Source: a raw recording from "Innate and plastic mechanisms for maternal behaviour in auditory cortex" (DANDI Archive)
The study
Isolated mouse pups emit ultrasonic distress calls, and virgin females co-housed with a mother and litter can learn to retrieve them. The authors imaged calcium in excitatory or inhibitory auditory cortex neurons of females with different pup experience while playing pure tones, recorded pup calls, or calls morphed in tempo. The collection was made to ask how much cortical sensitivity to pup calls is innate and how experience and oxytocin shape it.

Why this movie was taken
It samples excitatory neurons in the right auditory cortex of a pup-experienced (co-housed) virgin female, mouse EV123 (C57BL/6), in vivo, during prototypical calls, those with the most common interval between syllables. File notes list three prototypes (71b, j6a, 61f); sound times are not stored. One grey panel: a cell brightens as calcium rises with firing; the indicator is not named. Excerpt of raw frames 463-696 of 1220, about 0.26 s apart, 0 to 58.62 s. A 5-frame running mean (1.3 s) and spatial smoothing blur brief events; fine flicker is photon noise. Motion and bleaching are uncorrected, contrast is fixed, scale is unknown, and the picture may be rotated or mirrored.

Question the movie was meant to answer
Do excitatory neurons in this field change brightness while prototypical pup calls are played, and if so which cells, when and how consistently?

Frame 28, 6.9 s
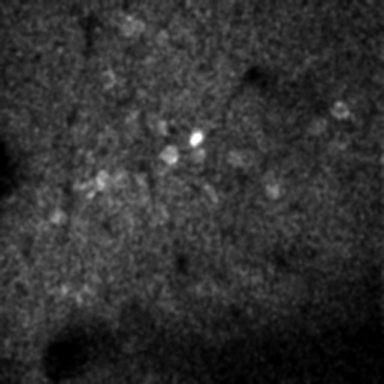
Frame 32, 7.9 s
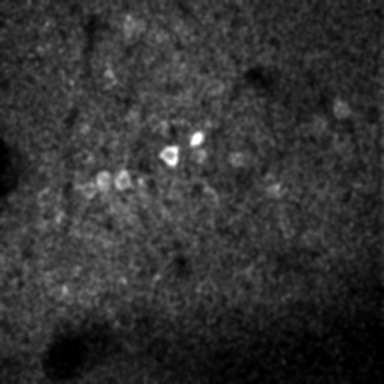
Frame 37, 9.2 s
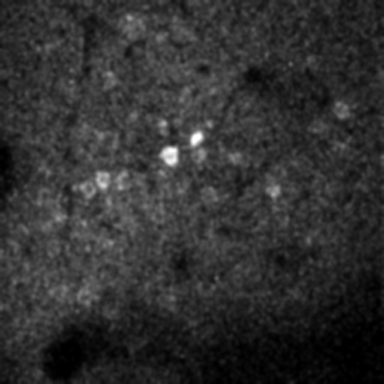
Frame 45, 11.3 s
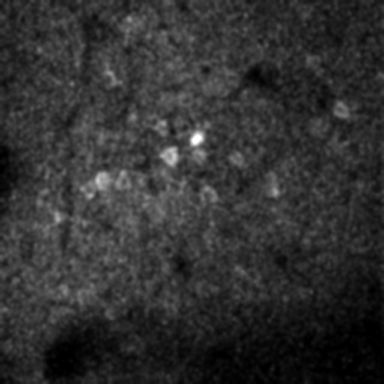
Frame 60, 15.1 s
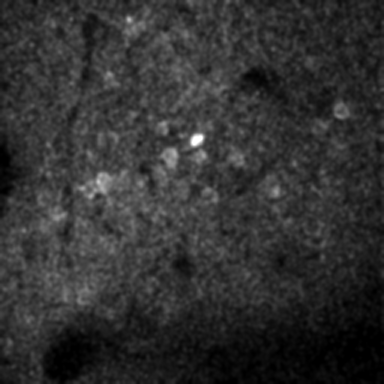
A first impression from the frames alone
Edge-neuron and neuropil events recur at three times the 10.2 s cycle, as a rotation of three call prototypes would predict. Seen: the edge neuron bursts at about 25.9 and 56.1 s, about 30 s or three cycles apart. Neuropil rises were noted near 5.1 and 35.6 s and near 25.6 and 56.1 s, two pairs also three cycles apart. None was noted near 15.4 or 46 s, the remaining pair. The file lists three prototypes. Inference: if they play in fixed rotation about 10.2 s apart, the edge neuron may prefer one prototype and the neuropil may respond to two. The evidence is thin. Two events placed at random in six cycles fall three apart one time in five, and each prototype would have only two repeats. The edge neuron flickers near 36 s, and the other edge neuron fires at 35.8 s with no clear partner near 5 s.

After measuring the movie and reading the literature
Call-timed cortical flashes; three-call rotation not shown
In a mouse hearing pup calls, the tissue glow and one neuron at the edge of the picture brighten on a 10.24-second beat that is probably the call playback, but six beats are too few to show that responses follow a repeating order of three calls.

The decisive tests, the stimulus log and a fold of all 1220 frames, cannot be run here. The excerpt has six cycles, so no pairing test can fall below p = 0.067, and a modest rotation would usually be missed. What follows limits the three-call idea without excluding it.

A 10.24 s beat is present. Neuropil, the mesh of fine processes between cell bodies, follows a 40-frame period that explains 64% of its variance. The rise is clear on 3 of 6 beats. The only other prototype-only movie, from a pup-naive mouse, has the same period at nearly the same phase, with 3 of 5 beats clear. The other four movies do not show it, including the same mouse hearing morphed calls. Two mice sharing a beat tied to the frame count suggests triggered playback. That it is sound is inferred.

The edge neuron is real. It bursts at 25.9 and 56.1 s, with a weak event at 35.8 s. A matching cell in the morph movie of the same field fires on trials 3, 4 and 6. All six events fall at phases 4 to 9 of the 40-frame cycle, although in the morph movie alone several phases fit equally well. I claim a probable call-responsive neuron, one cell in one mouse. Most other active cells do not follow the beat.

The threefold pattern splits. For the edge neuron it is as good as six cycles permit, p = 0.067, but the neuron was noticed because of its timing, and two random cycles are three apart one time in five. For neuropil it fails. The event at 5.1 s is no larger than the supposed blank at 15.4 s and far smaller than its partner at 35.6 s. Pairing gave p = 0.13 to 0.87 over 27 measures. Population and pixel patterns, and the naive recording, gave no support.

Running averages of five frames blur timing and smooth amplitudes but cannot create a 40-frame beat shared between recordings. Excerpting limits the count to six and could make a chance spacing look regular. Repeated frames, lateral drift and added light do not explain the large events; small rises are less secure, and axial motion was not measured.

The source paper could not be opened. The nearest paper read, PMC11538960, already describes sparse responses to single vocal sounds, and PMC12685297 describes trial variability. Ordinary call-evoked activity of variable size is the best account, about 70%.

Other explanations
Probabilities overlap where stated.

1. Fixed rotation of three prototypes with a prototype-preferring edge neuron: about 13%. For: bursts on cycles 3 and 6, p = 0.067; most favourable neuropil measures p = 0.13; weak power for small effects. Against: neuropil 1.5 versus 5.3% and 4.7 versus 2.8% within proposed pairs; naive recording p = 1.0 for population vectors and 0.33 to 0.40 for neuropil.

2. Shuffled call order, the edge neuron preferring a call that happened to fall on cycles 3 and 6: about 20%, overlapping the main explanation. Untestable without the log.

3. Spontaneous activity unrelated to sound: about 7% for the edge neuron. Against: phases of its 6 events. For: most active cells here do not follow the beat; the bright neuron (170,154) peaks at frames 14, 34, 88 and 219.

4. Movement or light artefact: about 3% for the large events. Lateral shifts are small and dark areas do not follow. Axial movement was not measured and could add to the dip after each rise.

5. Sound-triggered arousal or startle in neuropil, varying with state: about 20% as a contributor. Untestable without face or pupil video.

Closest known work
Nearest opened: PMC11538960 (passages read). Same: two-photon calcium responses to repeated vocal sounds in layer 2/3 mouse auditory cortex, most cells responding to one syllable only. Differs: mice at P12 to P21, adult male calls, neuropil subtracted. Left as new: nothing general; one unreported-as-far-as-known cell active in two recordings.

PMC7677212 (source; tried, not available; abstract only through the record): same data, call-evoked responses. Triplet order unknown.

PMC12685297 (passages read): repeated identical sounds activate different ensembles with high trial variability. Same: explains uneven responses. Differs: tones and holography.

PMC5830453 (passages read): call-tagged neurons in mothers respond similarly to different pup calls. Same: pup calls. Differs: electrophysiology; speaks against strong exemplar preference.

PMC8387235 (passages read): co-housing, single units and photometry. Differs: no call-order test.

PMC13321355 (passages read): brain-wide pup-call responses with maternal experience. Differs in method.

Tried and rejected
Neuropil triplet pairing over 27 measures and waveform (none below p = 0.13). Population and pixel-map similarity (p = 0.20 to 0.87). Same tests in the naive recording (p = 0.33 to 1.0). Not rejected: the edge neuron's own pairing, p = 0.067. 40-frame beat in the morph, mixed-call and co-housed morph movies: absent (p = 0.16 to 0.98); their trial timing may differ, so they do not test triplets. My earlier wording that neuropil responds to most playbacks was rejected: 3 of 6 here, 3 of 5 in the naive mouse. Tests that cannot be run: fold of all 1220 frames (excerpt only), stimulus log, axial motion, arousal.

